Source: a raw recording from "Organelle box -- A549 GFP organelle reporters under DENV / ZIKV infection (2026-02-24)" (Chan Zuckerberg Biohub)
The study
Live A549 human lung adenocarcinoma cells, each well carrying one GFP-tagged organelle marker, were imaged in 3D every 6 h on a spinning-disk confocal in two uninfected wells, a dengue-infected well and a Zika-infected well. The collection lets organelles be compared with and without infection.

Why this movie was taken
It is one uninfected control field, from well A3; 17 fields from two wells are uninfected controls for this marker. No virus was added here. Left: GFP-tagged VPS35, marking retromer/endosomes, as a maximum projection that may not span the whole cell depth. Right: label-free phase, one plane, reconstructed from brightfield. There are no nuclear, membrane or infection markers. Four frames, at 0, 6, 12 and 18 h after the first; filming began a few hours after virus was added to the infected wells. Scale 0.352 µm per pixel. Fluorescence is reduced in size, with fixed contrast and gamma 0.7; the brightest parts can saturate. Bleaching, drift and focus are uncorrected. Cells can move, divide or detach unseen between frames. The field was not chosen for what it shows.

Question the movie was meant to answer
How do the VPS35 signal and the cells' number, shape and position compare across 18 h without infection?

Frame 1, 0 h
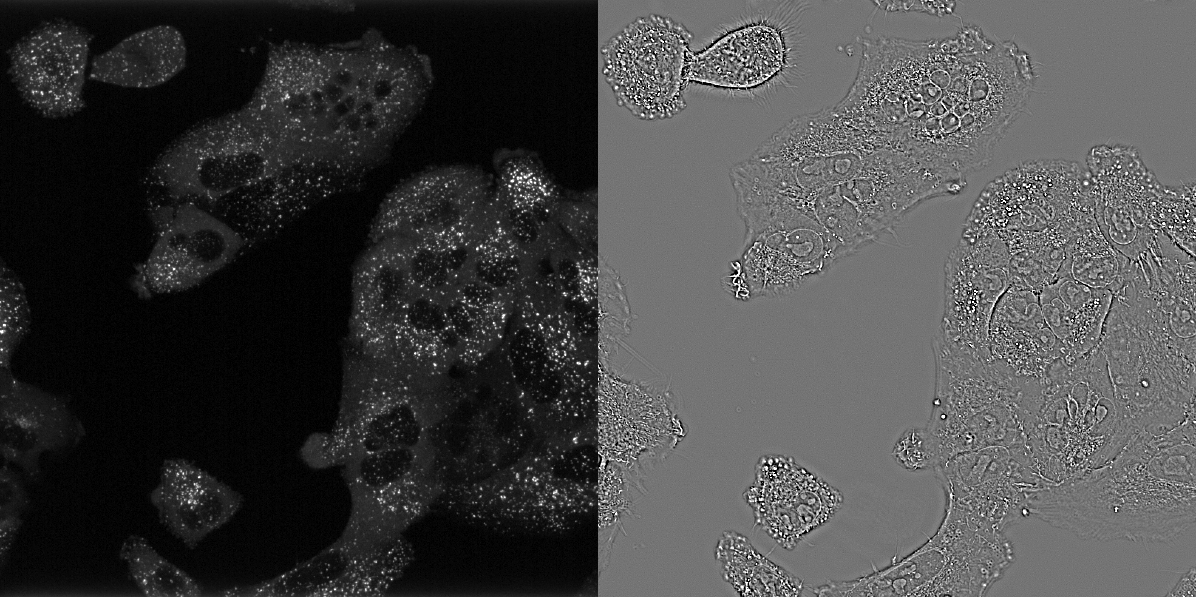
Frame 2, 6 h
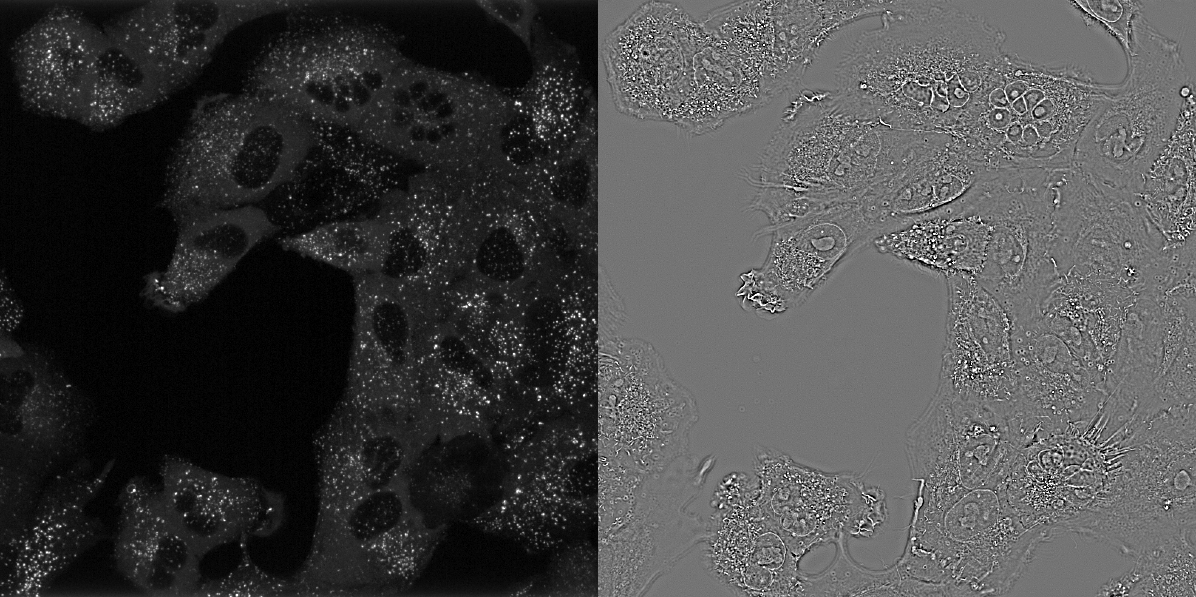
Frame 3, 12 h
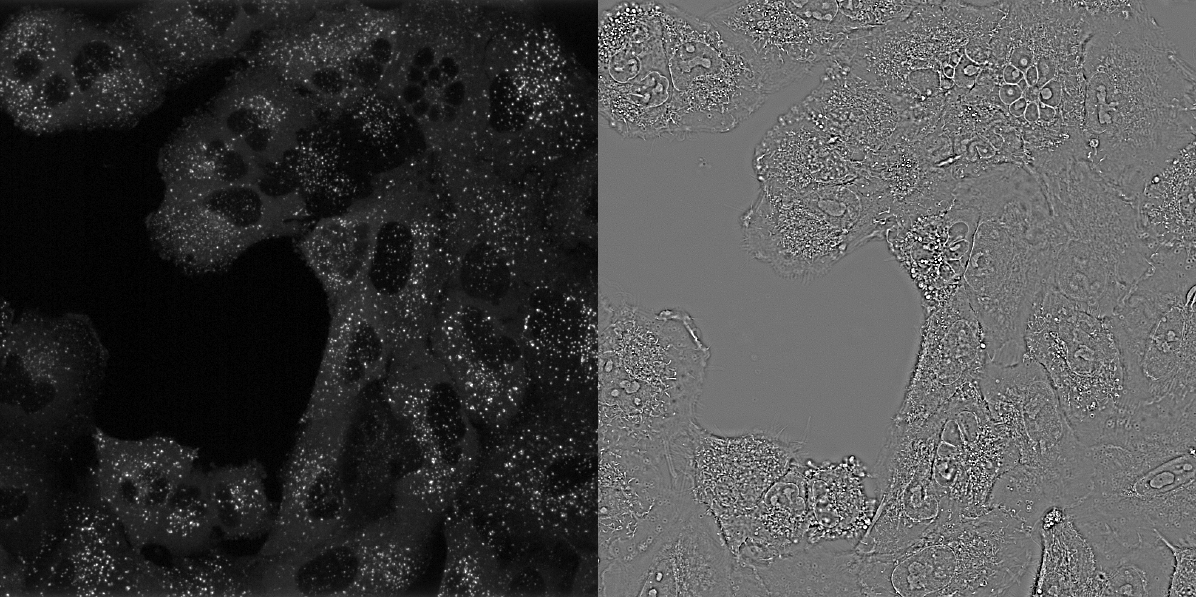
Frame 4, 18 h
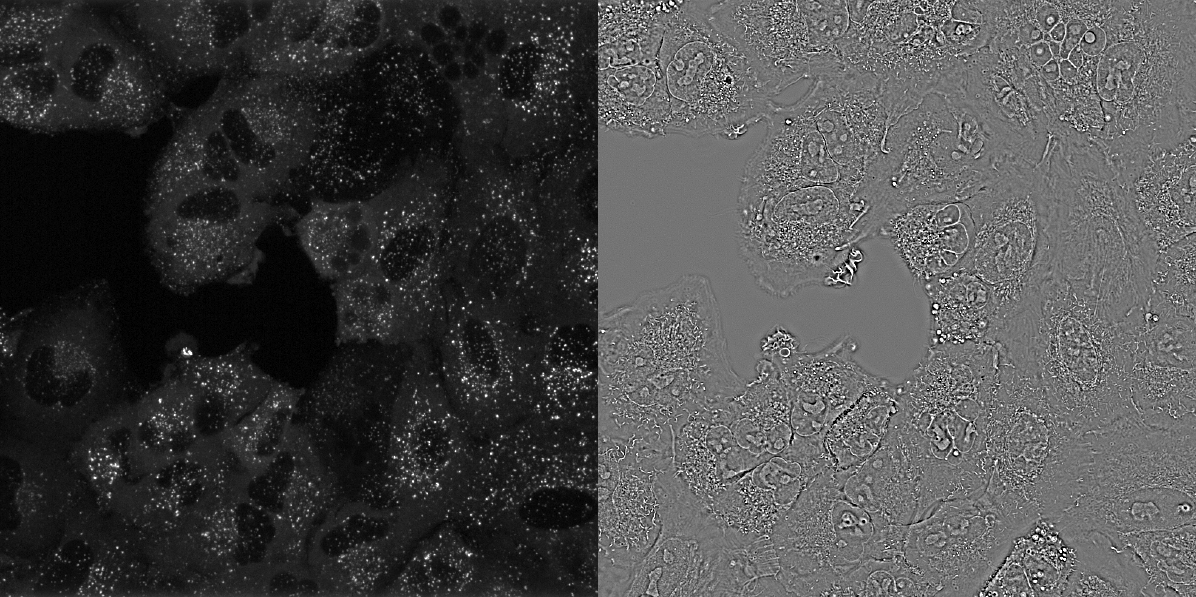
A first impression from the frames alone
Extensively multilobed or multimicronucleated nuclei persist for 18 h in spread cells. Frames: a dozen or so round compartments exclude VPS35 and several hold nucleolus-like bodies in phase. One cluster is seen at 0 h and two from 6 h, and by 18 h these lie in cells of different haze. The host cells stay flat, joined to neighbours and full of puncta. Established knowledge: mitotic slippage or failed cytokinesis can give fragmented nuclei, while apoptotic fragmentation usually comes with shrinkage and detachment. Inference: these are viable, abnormally divided cells in an uninfected well. They could be mistaken for virus-induced vacuoles if the same shape appears in infected wells. It is open whether one cell divided or two such cells were adjacent from the start.

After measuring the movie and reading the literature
Uninfected lung cancer cells with flower-like, many-part nuclei
In a dish that received no virus, one flat lung cancer cell shows about nine small nucleus-like compartments arranged like petals at 6, 12 and 18 hours, beside a neighbour with about five or six, and neither looks as if it is dying.

DNA and lamina were not imaged, no division was filmed, and no untagged cells were available. What follows is therefore a strong reading of shape, with cause untested.

Two cells in one uninfected field carry petal-like clusters of round, VPS35-excluding compartments, visible in both channels in all four frames. By hand there are 13 at 0 h, then nine in the right cell at 6, 12 and 18 h, and six, five and five in the left, where the later counts are uncertain. Nine was not returned at every time by the automatic detector. Cytoplasmic haze separates neighbouring right-cell bodies in 25 of 26 adjacent pairs.

They are most probably nuclear. The GFP left inside at 6-18 h (0.16-0.44 of local haze) overlaps ordinary nuclei (0.20-0.69, n=6), whereas a hole and a gap gave 0.08 and 0.05. Rims are smooth, and about four or five of nine hold a nucleolus-like body. About half do not, in this one plane, and no known vacuole was measured. The hosts stay spread with puncta at the sampled times, which is unlike apoptosis. Area rises mainly before 6 h and not in the left cell afterwards, so I do not lean on growth.

Could imaging have made it? The phase panel is one plane and the GFP a maximum projection, so one deeply lobed nucleus could look like many; haze ridges could be grooves. Projection alone would not create the rosette, since phase shows it independently. Six-hour sampling leaves identity of single bodies open: alignment was near chance.

Two cells at 0 h is the simpler reading, but the 8+5 split was made knowing the later groups, and no boundary is visible. Division before 6 h is not excluded, and sisterhood is a guess.

The nine-petal form recurred in 0 of 5 movies. Lobed nuclei of two to five parts were seen in 3 of 3 other control fields, and groups of five or more lobes in 2 of 2 infected fields, by eye. This says nothing about infection. It does warn that nuclear lobes occur without virus and should not be scored as virus-induced vacuoles.

No paper accompanies the record. The nearest I opened, PMC5717346, describes multi-micronucleated cells persisting for days after drug-treated mitosis; PMC6199859 reports polynucleated A549 after staurosporine, not in untreated cultures. What remains is one untreated example of a known abnormality. The archive's nucleus prediction would be a first check; DNA and lamin staining would settle it.

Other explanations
1. Fluid vacuoles or swollen endosomes: about 0.05. For: round, packed, VPS35-negative, half without nucleolus. Against: nucleus-like haze, nucleoli, no other nucleus. The reference hole and gap are not proven vacuoles, so no vacuole positive control was run.
2. Apoptotic fragmentation: below 0.03. Against: spread host at sampled times, no shrinkage.
3. One multilobed nucleus with parts joined out of plane: about 0.35 for at least some parts. Against full fusion: cytoplasmic ridges in 25 of 26 adjacent pairs. A ridge in a projection may be a surface groove, so this is not excluded.
4. Fusion of many ordinary cells: about 0.05; bodies are small.
5. One cell that divided between 0 and 6 h: about 0.25; not excluded by 6 h sampling.
6. Tag or culture stress as cause: untested.

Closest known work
Nearest: PMC5717346 (opened, passages), a review: cells leaving drug-treated mitosis are multi-micronucleated, decondense chromatin and persist for days, unlike apoptotic cells. Same: shape, persistence. Differs: drug, DNA stain, other lines. Left as new: only an untreated A549 VPS35-reporter example, n=2 cells in one field.
PMC6199859 (opened, passages): staurosporine makes A549 polynucleated; a significant polynucleated fraction seen in treated, not untreated, cultures. Same line; differs by drug.
PMC8035210 (opened, passages): induced multinucleated RPE1 cells arrest with lasting DNA damage.
PMC13672370 (opened, passages): slippage gives irregular nuclei in RPE-1.
PMC5343895 (opened, passages): adherent viable multinucleated giant cells after irradiation.
PMC13325660 (abstract in a check, passages): viable spontaneous multipolar mitosis, MCF10A; micronucleated HeLa.
PMC5180086, PMC9093132 (abstracts only): Zika and mitotic abnormality in neural progenitors.

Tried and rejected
First detector run gave no output; rerun. Inspection of eight cluster calls showed mostly gaps and borders (4 of 5 in other controls; 3 of 3 in the main field), so its counts are not used as frequencies. Rigid alignment was near chance. A 0 h boundary was sought and not found. Phase-maximum nucleolus scoring was dropped because rims enter the disc. Area growth is not used as evidence for nuclear identity: it lacks a control, is mostly before 6 h, and is absent on the left after 6 h.

